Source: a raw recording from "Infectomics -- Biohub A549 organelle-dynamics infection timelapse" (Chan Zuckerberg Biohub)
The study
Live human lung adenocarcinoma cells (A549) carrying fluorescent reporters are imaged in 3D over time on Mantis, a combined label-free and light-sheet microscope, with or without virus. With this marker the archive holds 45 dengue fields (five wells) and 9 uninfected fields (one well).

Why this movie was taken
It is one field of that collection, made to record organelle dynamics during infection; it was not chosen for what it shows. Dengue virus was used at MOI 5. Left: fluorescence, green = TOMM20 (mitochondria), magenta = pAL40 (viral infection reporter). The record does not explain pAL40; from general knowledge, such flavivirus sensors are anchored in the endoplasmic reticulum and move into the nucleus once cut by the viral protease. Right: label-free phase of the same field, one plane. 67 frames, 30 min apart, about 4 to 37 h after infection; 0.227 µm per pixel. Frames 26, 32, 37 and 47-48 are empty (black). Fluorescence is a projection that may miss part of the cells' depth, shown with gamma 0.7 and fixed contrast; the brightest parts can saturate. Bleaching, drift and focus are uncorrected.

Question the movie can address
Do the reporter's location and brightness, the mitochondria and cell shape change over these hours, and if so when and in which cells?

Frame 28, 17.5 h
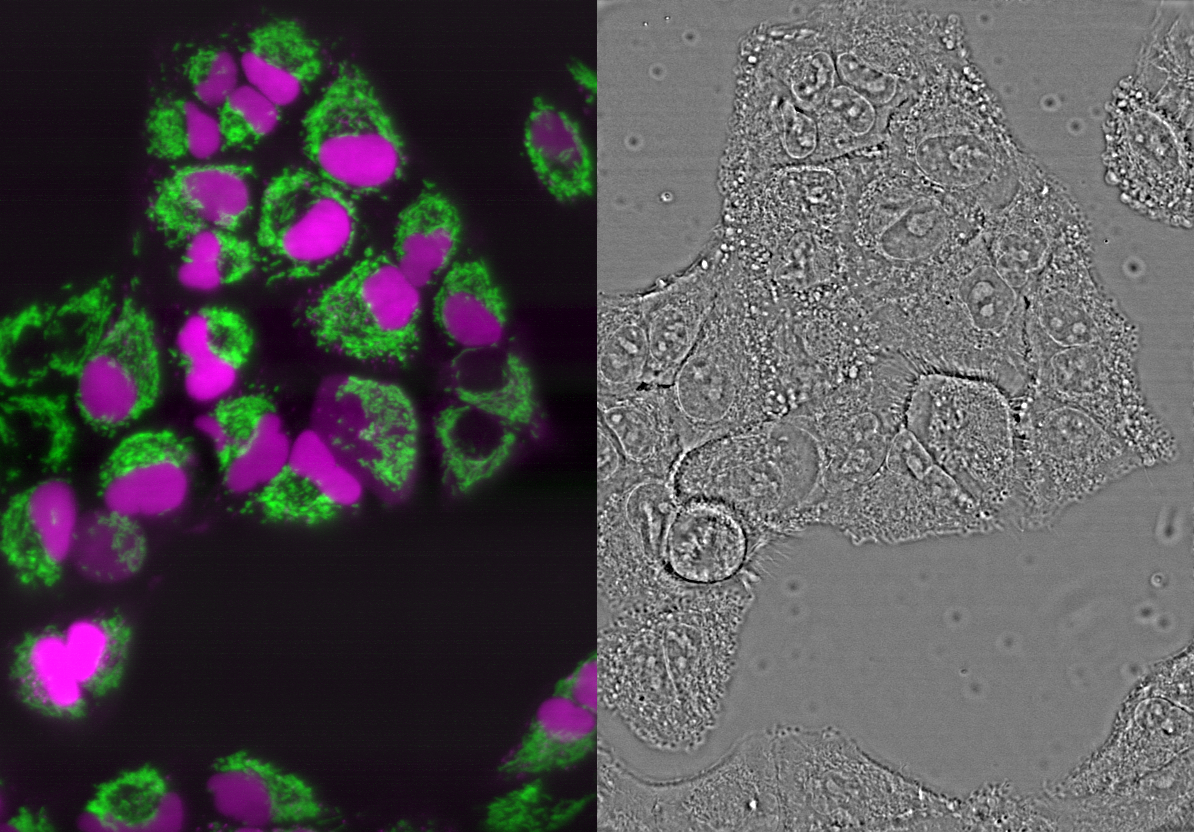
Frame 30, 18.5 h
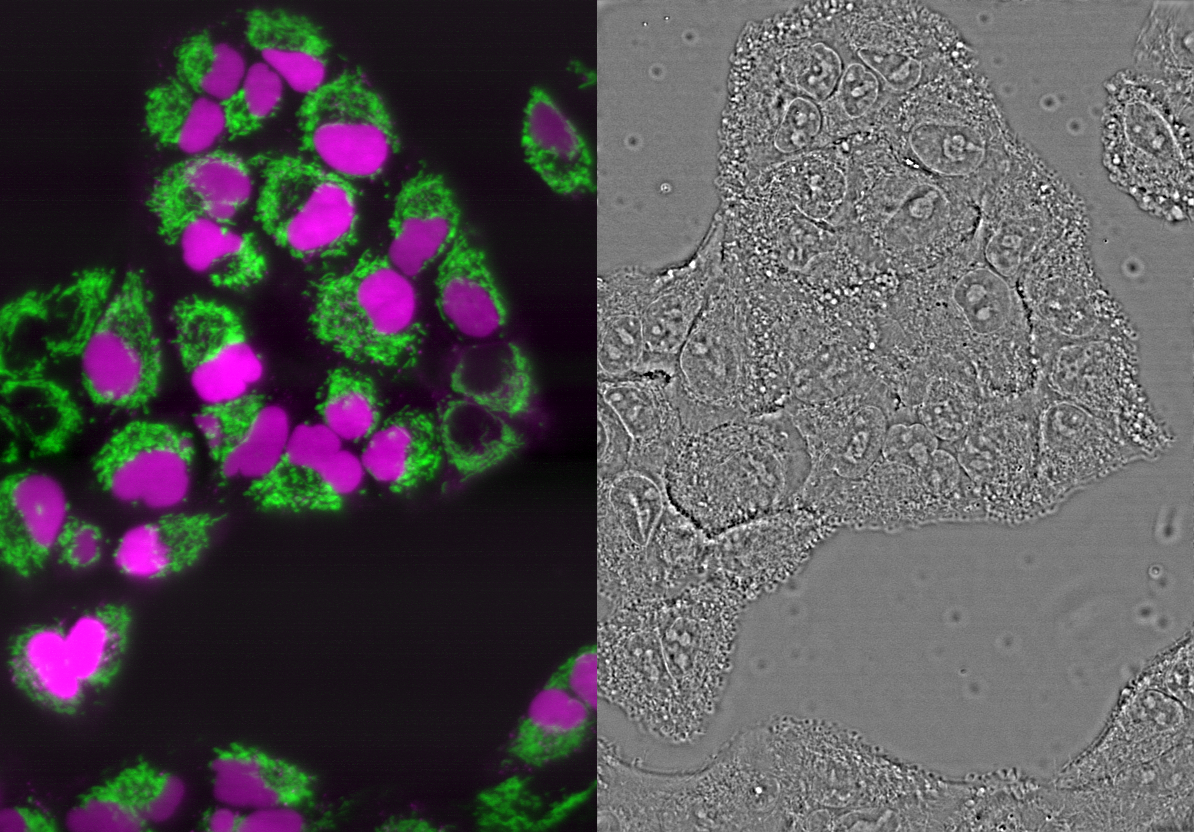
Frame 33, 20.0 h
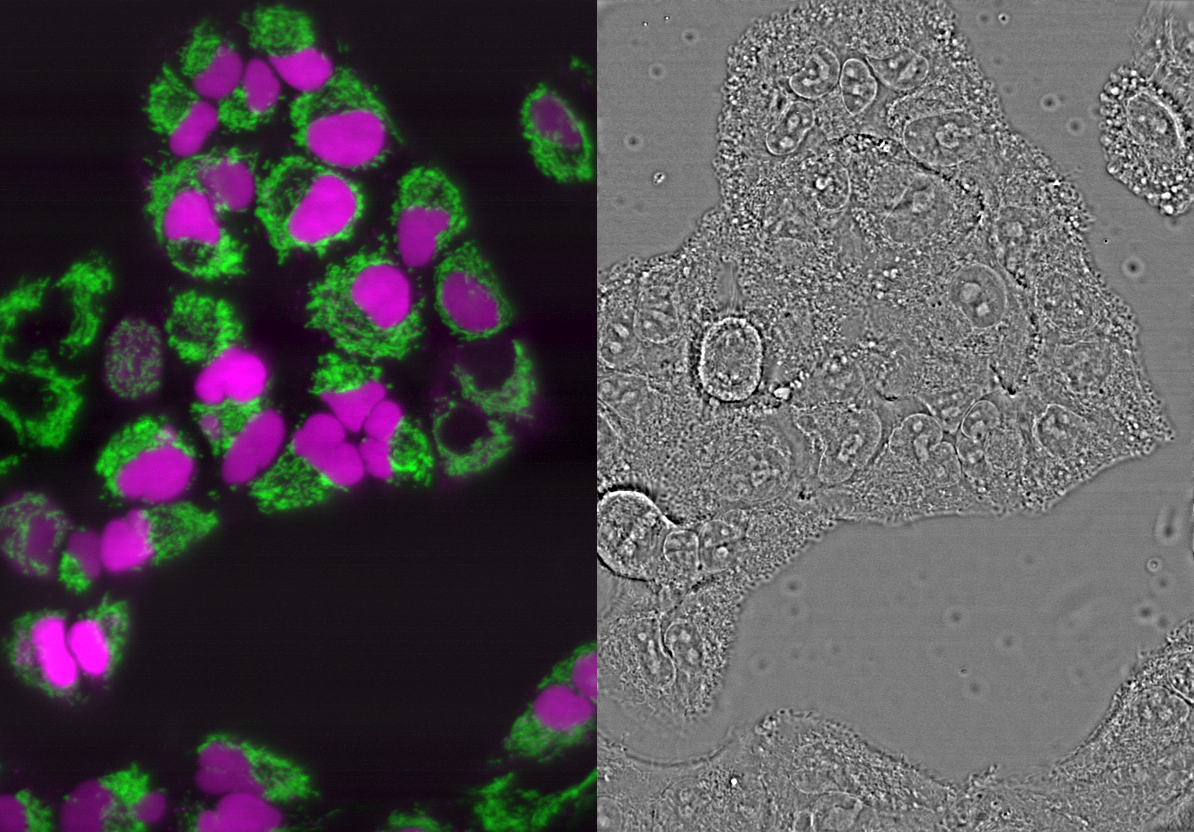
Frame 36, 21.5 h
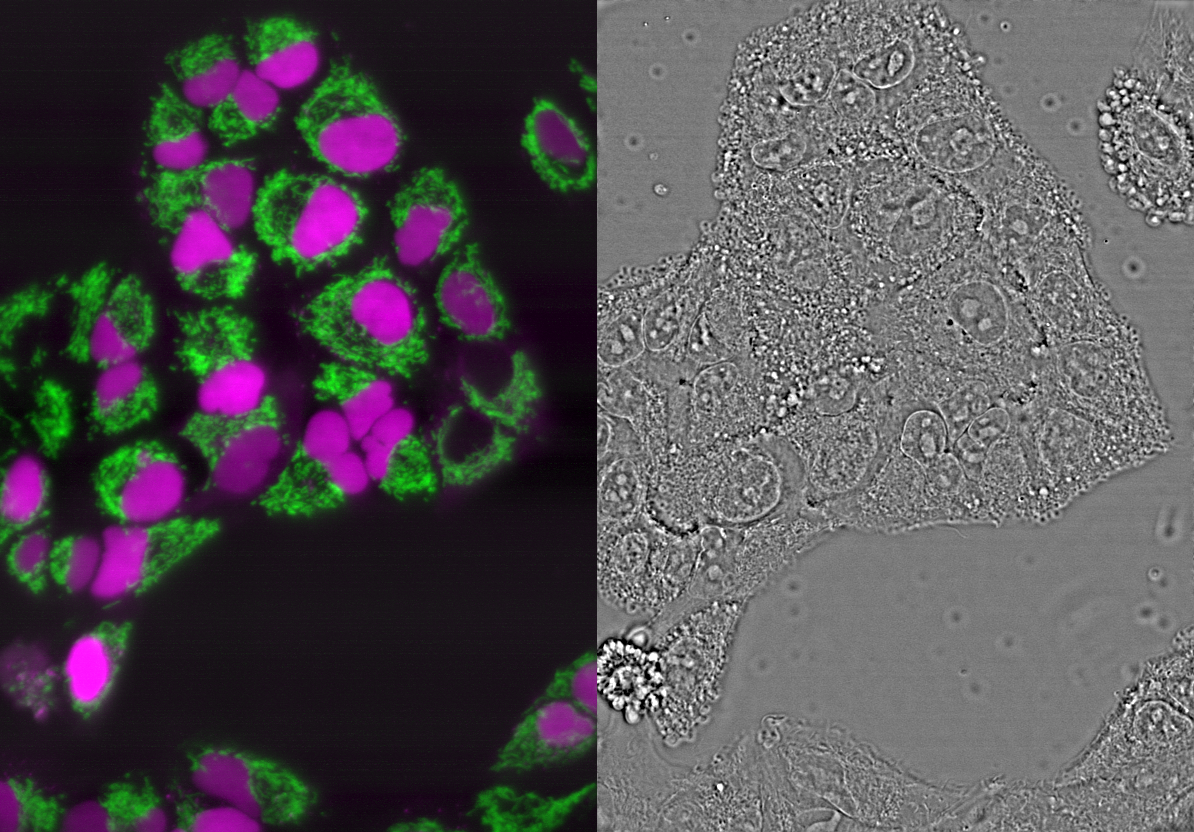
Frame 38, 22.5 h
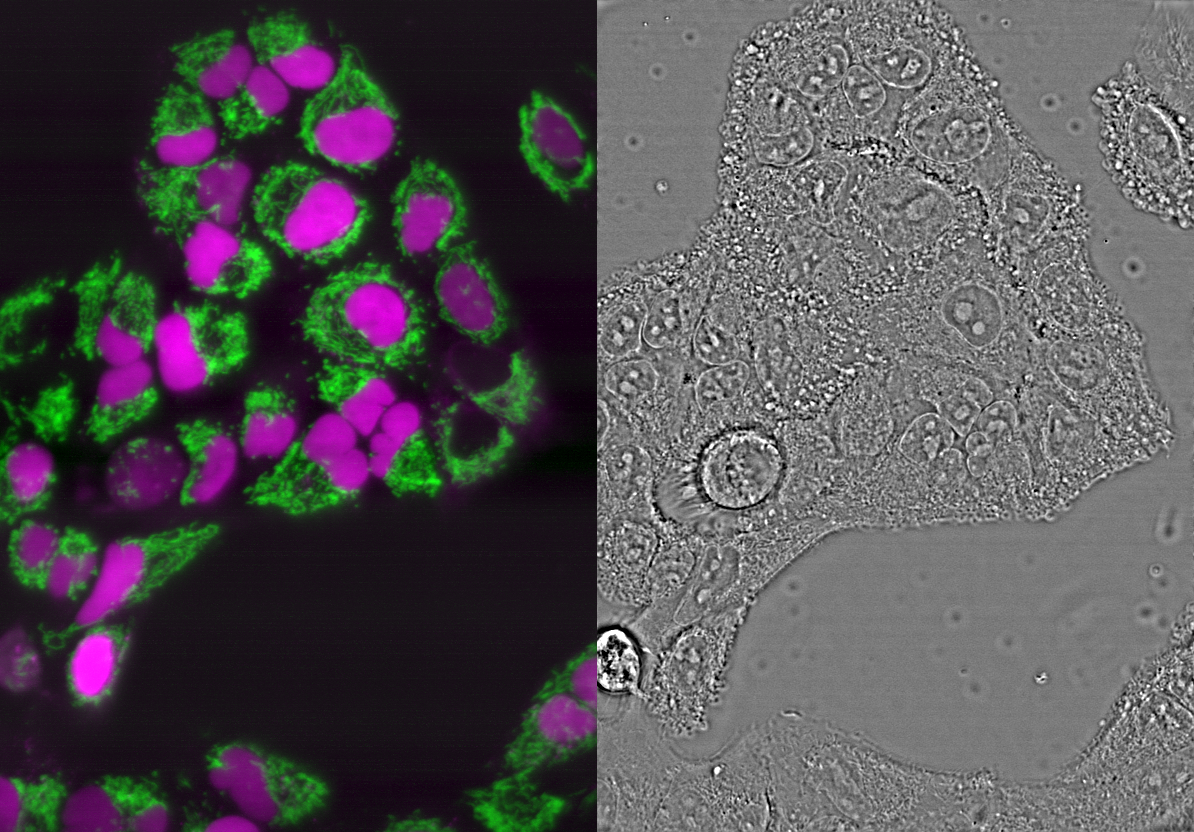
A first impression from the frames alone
Nuclei that cup a ball or ring of mitochondria seem to take that form within about an hour of mitosis, then keep or regain it. Seen: at 17.0 h, an hour after dividing, the lower notch daughter's nucleus is dumbbell-shaped around a compact mitochondrial mass. It rounds up, then becomes two-lobed again beside a TOMM20 ring, and stays two-lobed late. In the lower left, a nucleus already curves beside a mitochondrial ball about 23.5-25.5 h, soon after the local division, long before the obvious crescent and ring at 33-37 h. Inference: the shape may be set when the envelope re-forms around a dense centrosomal or ER mass, and later maintained, rather than arising only from slow late pressure. If virus-remodelled ER is that mass, infection could change how nuclei are rebuilt after mitosis. Lineage is less certain in the crowded lower left.

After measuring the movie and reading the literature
Cupped nuclei after division, also without virus
In two dengue-infected lung cells the nucleus comes to curve around a ball of mitochondria hours after division, with only a brief or slight curve just after dividing, and at least one pair of uninfected daughter cells also had lobed nuclei beside such a ball within about an hour.

The claim that cupped nuclei are set at mitosis and kept needs a rate per division in infected and uninfected cells, a like-for-like nuclear mask, and markers. None was available or run, so the causes are untested. What can be tested is timing in the two named cells, and it goes largely against retention.

The notch cell divides between 15.5 and 16.0 h. One daughter's nucleus is a dumbbell beside a compact mitochondrial mass at 17.0 h (solidity 0.84-0.87) and 17.5 h (0.80-0.84). By 18.0 h it is near-convex (0.96) and stays 0.95-0.97 to 21.5 h. It later elongates with a shallow notch that at 24.5-26 h faces away from the mitochondria, and becomes deeply two-lobed toward them only from about 32 h (0.83 at 36 h). The lower-left cell rounds at 22.5 h and has two daughters at 23.0 h. Its nucleus is slightly curved at 23.0 h (0.92), near-convex at 23.5-24.5 h (0.95-0.97), a crescent from 25.0 h (0.88), and reaches 0.74 by 37 h with fluctuations. So 1 of 2 cells had a clear early cup, 0 of 2 kept it continuously, and 2 of 2 were cupped late. In favour of the first reader, the first concavity in both is close to mitosis.

Uninfected cells show that virus is not required for the early form: in A_2_001001, 2 of 2 daughters of one division have lobed nuclei against a mitochondrial ball about 0.5-1.5 h after separation, and the upper one looks folded again later. In A_2_001000 one daughter has a cup-shaped hole for hours (hole solidity 0.59-0.85 in usable frames), but its phase outline is oval, so overlap in projection could produce it. Other uninfected daughters look rounded, and I did not count them; all come from one well.

Projection cannot easily create concavity in a reporter-filled nucleus, but rotation of a folded nucleus could alter its apparent depth over time.

My reading, as inference: brief moulding beside the organelle mass after division, then a separate later concavity. Infection may contribute to the second (about 35%); the fraction of low-solidity masks rises modestly in 2 of 3 dengue fields, without an uninfected match. The nearest paper opened, PMC8699624, already reports a concave, bean-like nucleus beside a toroidal Zika compartment. What remains new is only timing in two dengue-infected cells. PMC4350100 and PMC13672370 show microtubule-linked misshaping of new nuclei under perturbation; the latter finds normal daughters quite stable. No paper accompanies the record.

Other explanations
A. Shape set at envelope reassembly and retained (first reader). For: dumbbell about 1 h after division in 1 of 2 cells, slight curvature (0.92) at the first post-division frame in the other; the equivocal uninfected A_2_001000 daughter does keep an early cup for hours. Against: 2 of 2 dengue nuclei return to 0.95-0.97 before the late cup, and the notch cell's notch at times faces away from the mitochondria. A positional memory without visible cupping is not excluded. About 15%.

B. Infection changes post-mitotic rebuilding. For: both cells are reporter-positive. Against: same early form in 2 uninfected daughters. Rate difference not measured. About 7%.

C. Projection or overlap illusion. The uninfected A_2_001000 daughter looks oval in the single phase plane, so its cup-shaped hole may be organelles above or below the nucleus. Less likely for the two dengue cells, whose reporter-filled masks are themselves concave, but tilt of a folded nucleus could change apparent depth, including the late deepening. About 15% for the late deepening.

D. Squeezing by neighbours. The lower-left cell lies in a crowded row with another nucleus against its convex side. Not separable here.

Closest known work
Nearest: PMC8699624 (opened at keyword passages): Zika infection; toroidal ER-derived viroplasm (60% of infected cells at 24 h), nucleus 'typically distorted into a concave bean-like shape' beside it; text cites Figure 1a-e,h and Movie S1 (not viewed). Same: concave nucleus around a ring-like juxtanuclear mass in a flavivirus infection. Differs: Zika not dengue, ER not mitochondria; the keyword 'mitosis' gave no passage. Left as new: only the timing relative to division in two dengue-infected A549 cells, and a similar early form in one uninfected division.

PMC13517270 (opened in passages): Zika NS3 builds a replication-compartment-like structure; cites the centrosome in the toroid core. No nuclear-shape passage returned.

PMC10754076 (searched inside): flavivirus main perinuclear replication compartments; no match for the terms searched.

PMC13288479 (searched inside): West Nile/Zika aggresomes, A549; no match for nuclear shape terms.

PMC4350100 (opened in passages): YB-1 loss misplaces microtubules at telophase and gives lobulated nuclei. Differs: knockdown, no virus.

PMC13672370 (opened in passages): after mitotic slippage soft G1 nuclei are indented by microtubules; normal diploid RPE-1 shape is quite stable in early G1, which does not support general moulding of normal daughters.

PMC3447744 (abstract only): cytomegalovirus kidney-shaped nucleus around its assembly compartment.

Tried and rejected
- Union masks for split lobes at frames 27, 28, 53, 55, 57, 67: single-lobe solidity was misleading.
- Automatic mitosis detection from phase texture returned 335-404 peaks per movie, mostly not divisions; used only to pick 27 uninfected candidates for viewing, several of them not divisions, not scored blind. No rates claimed.
- Dark-hole segmentation of the uninfected A_2_001000 daughter: 0.59-0.85 in valid frames 29-52, 0.84-0.91 at frames 58, 62, 64; leaked at 27, 28, 50, 54, 56, 60 and undersized at 26 and 40; phase looks oval. Suggestive only, and not the same measure as the reporter mask.
- Population solidity in dengue fields, untimed to mitosis, with merged neighbours and repeated cells. Median 0.94-0.97 from 10 h on. Fraction below 0.88 for 16-22, 22-28, 28-34, 34+ h: main 0.03, 0.12, 0.11, 0.21; B4 0.10, 0.13, 0.18, 0.18; A3 0.09, 0.09, 0.05, 0.11. A modest rise in 2 of 3 fields, which favours late infection-linked cupping, but crowding and merging rise too and there is no matching uninfected measure, so it is not used as evidence either way.
- Two panels of a check were mis-aimed and ignored.

